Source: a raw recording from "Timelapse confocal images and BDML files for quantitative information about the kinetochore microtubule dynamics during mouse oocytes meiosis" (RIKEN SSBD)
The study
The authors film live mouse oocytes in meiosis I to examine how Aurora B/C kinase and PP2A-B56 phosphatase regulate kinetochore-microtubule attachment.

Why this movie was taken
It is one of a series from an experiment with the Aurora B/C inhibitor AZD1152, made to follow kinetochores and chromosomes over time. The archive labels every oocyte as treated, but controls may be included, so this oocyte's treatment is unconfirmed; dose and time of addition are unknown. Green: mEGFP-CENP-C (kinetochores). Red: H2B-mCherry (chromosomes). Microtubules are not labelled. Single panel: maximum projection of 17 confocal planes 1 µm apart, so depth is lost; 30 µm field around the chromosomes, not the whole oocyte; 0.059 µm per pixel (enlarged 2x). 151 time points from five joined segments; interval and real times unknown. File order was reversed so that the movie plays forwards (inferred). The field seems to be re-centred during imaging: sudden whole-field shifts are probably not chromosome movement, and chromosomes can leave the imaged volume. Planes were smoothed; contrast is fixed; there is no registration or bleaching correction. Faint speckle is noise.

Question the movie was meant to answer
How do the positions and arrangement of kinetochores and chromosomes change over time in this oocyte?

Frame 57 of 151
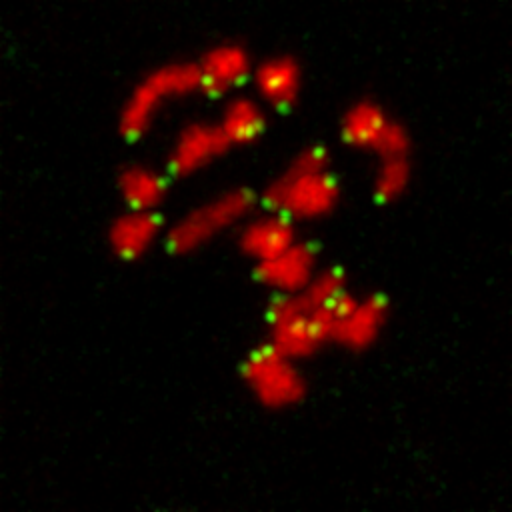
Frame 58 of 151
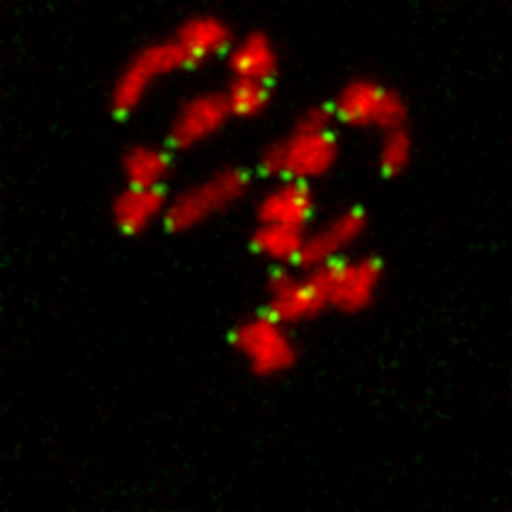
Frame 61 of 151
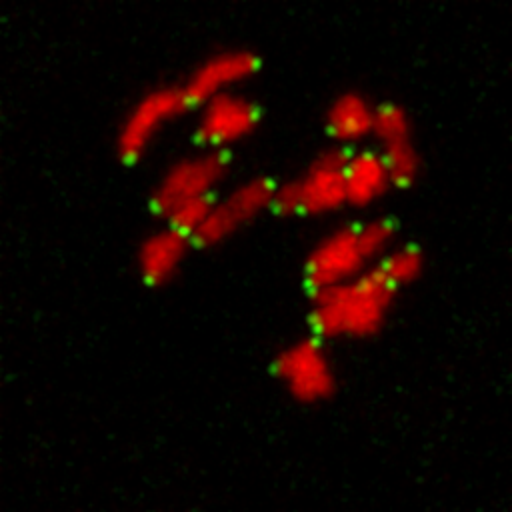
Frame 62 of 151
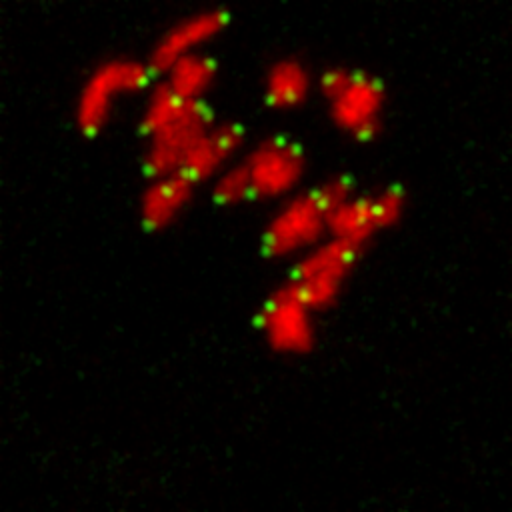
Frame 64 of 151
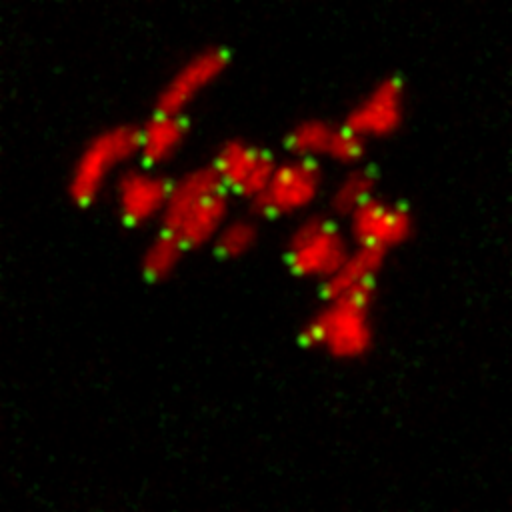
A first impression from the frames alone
Stretched bivalents meet end to end as tandem chains, then slide past one another to align. Seen: at frame 61 the top and left bivalents lie on nearly one line, with CENP-C of both at the junction. At frames 64-65 the far-right wedge and a slender bivalent form a second tandem pair. By frames 69-73 the top-left pair overlaps side by side, with CENP-C spots now inside the combined rod. Inference: if both members are bioriented, the two junction kinetochores are pulled toward opposite poles and must pass each other. They could be using the neighbour's kinetochore fibre or an antiparallel bridging bundle as a track. Other work describes a mono-oriented chromosome congressing along a neighbour's fibre; here both partners already look stretched. A temporary heterochromatin link between non-homologous centromeres is an alternative.

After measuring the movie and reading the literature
Stretched chromosome pairs slide past one another
In this mouse egg, two sets of already stretched chromosome pairs line up end to end in a flattened image and then slide alongside each other within a few frames, most simply as part of ordinary chromosome alignment, although no cause could be tested.

First, what could not be tested. Microtubules are not labelled and depth is collapsed, so neither real contact nor any mechanism can be shown. The test for more contacts than chance was run but is weak and mixed. The test for movement toward the equator was run on one pair and depends on the reference.

What is seen: midway through meiosis I the bivalents stretch and take up a common direction. In 2 of 2 pairs named by the first reader, bivalents line up end to end in projection and then slide side by side. For the left-top pair the inner kinetochores stay within 1.7 um from frame 61 to 65, then overlap by 1.0, 3.3 and 5.2 um at frames 66-68 and 4-6 um to frame 72, with a sideways offset of 0.3 um or less. The far-right pair does the same by eye, but was measured only at frame 66. The slide is over by frame 68, not 73, and the left-top group has three bivalents, not two.

Elsewhere: 3 of 3 other movies show such arrangements by eye, and passing was followed once in each of two, L4 and L5. These were chosen because visible. Oocyte treatments are unknown, so nothing follows about Aurora B/C.

Most likely these are staggered, stretched bivalents aligning independently (about 65%). The left-top pair comes closer to the chromatin centroid, 3.4 to 1.0-1.8 um, mainly through the left bivalent; but against a tilted line fitted to the rest it moves away, 3.4 to 5-6.5 um. The oblique plate leaves this open. Contacts within 1.2 um were not above shuffled levels in L4 and L5, but L4 at 1.8 um (10 vs 5.9, p=0.038) and the main movie (3 vs 0.9, p=0.041; 2 vs 0.5, p=0.07) lean to excess, uncorrected over 18 tests. Five added contacts among fifteen bivalents were detected in only 32% of runs.

Could the projection have produced it? The look of end-to-end contact, yes: bivalents at different depths would appear joined. The relative sliding itself cannot come from field shifts, since it is measured within the pair. Smoothing also merges nearby spots.

A microtubule track is untested. A chromatin link is less likely, since H2B in the gap is nearly dark at frames 62-63, although not at frame 64.

The nearest opened paper, PMC12457643, describes stretching and alignment of mouse oocyte bivalents. Only the description of tandem meeting and passing is left as possibly new, and the likely source paper could not be read.

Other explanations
1. Pure projection coincidence, bivalents never near one another (about 13%). For: 17 um of depth collapsed; no excess of close contacts in L4 or L5. Against: lateral offset 0.3 um or less over 12 frames in 1 pair. It overlaps with the main explanation.
2. Sliding on a neighbour's kinetochore fibre or bridging bundle (about 10%). For: low lateral offset; about 5 frames near contact, then fast passing; some shuffle results lean to excess. Against: parallel orientation gives the same picture; neighbouring k-fibres are weakly coupled in cultured mitotic mammalian cells (PMC7117910). Needs labelled microtubules and PRC1/CENP-E perturbation; cannot be run.
3. Steric jamming by the third bivalent, released at f65-66 (about 7%). For: it is at the junction during the pause. One case, untested.
4. Temporary heterochromatin link (about 4%). For: merged spots at f61 and f65. Against: nearly dark H2B gap at f62-63, separation by 1.7 um at f64, then passing by about 6 um with no thread seen. H2B may miss thin threads; FISH cannot be run.
5. Identity swap (about 1% for the event as a whole). Outer kinetochores are continuous, but individual frames near overlap were assigned by eye.

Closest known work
Nearest opened: PMC12457643 (passages), mouse oocyte meiosis I. Same: belt, stretching and alignment of bivalents at the equator as the spindle elongates; oscillations reported for the inner region. Different: passages read do not describe tandem meeting and passing. What is left as new is only that description.
PMC4481507 (passages): C. elegans bivalents move along lateral microtubule bundles; holocentric, not tandem pairs.
PMC7117910 (passages): mitotic cells, neighbouring k-fibres weakly coupled.
PMC7253481 (passages): Prc1 at mouse oocyte kinetochores in spindle bipolarization; no pair sliding in what I read.
PMC8699862 (passages): non-homologous centromere associations in mouse spermatocyte prophase.
PMC7924949 (abstract only): PRC1 and bridging fibres promote alignment in mitosis.
PMC2615114 (abstract only): heterochromatic threads between achiasmate homologs in Drosophila oocytes.

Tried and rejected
Drift removal by red phase correlation: shifts large and irregular, so pair-internal coordinates were used. Junction brightness as proof of two superimposed kinetochores: f65 and f66 are brighter than typical (24.0k and 26.0k vs medians 18.0k and 16.3k) but f61 is only 21.0k vs 18.5k, so not proven at f61. Tracking before f61: identities ambiguous at f57-60. Equator test: depends on the reference, so not decisive. Shuffle test: underpowered and mixed.

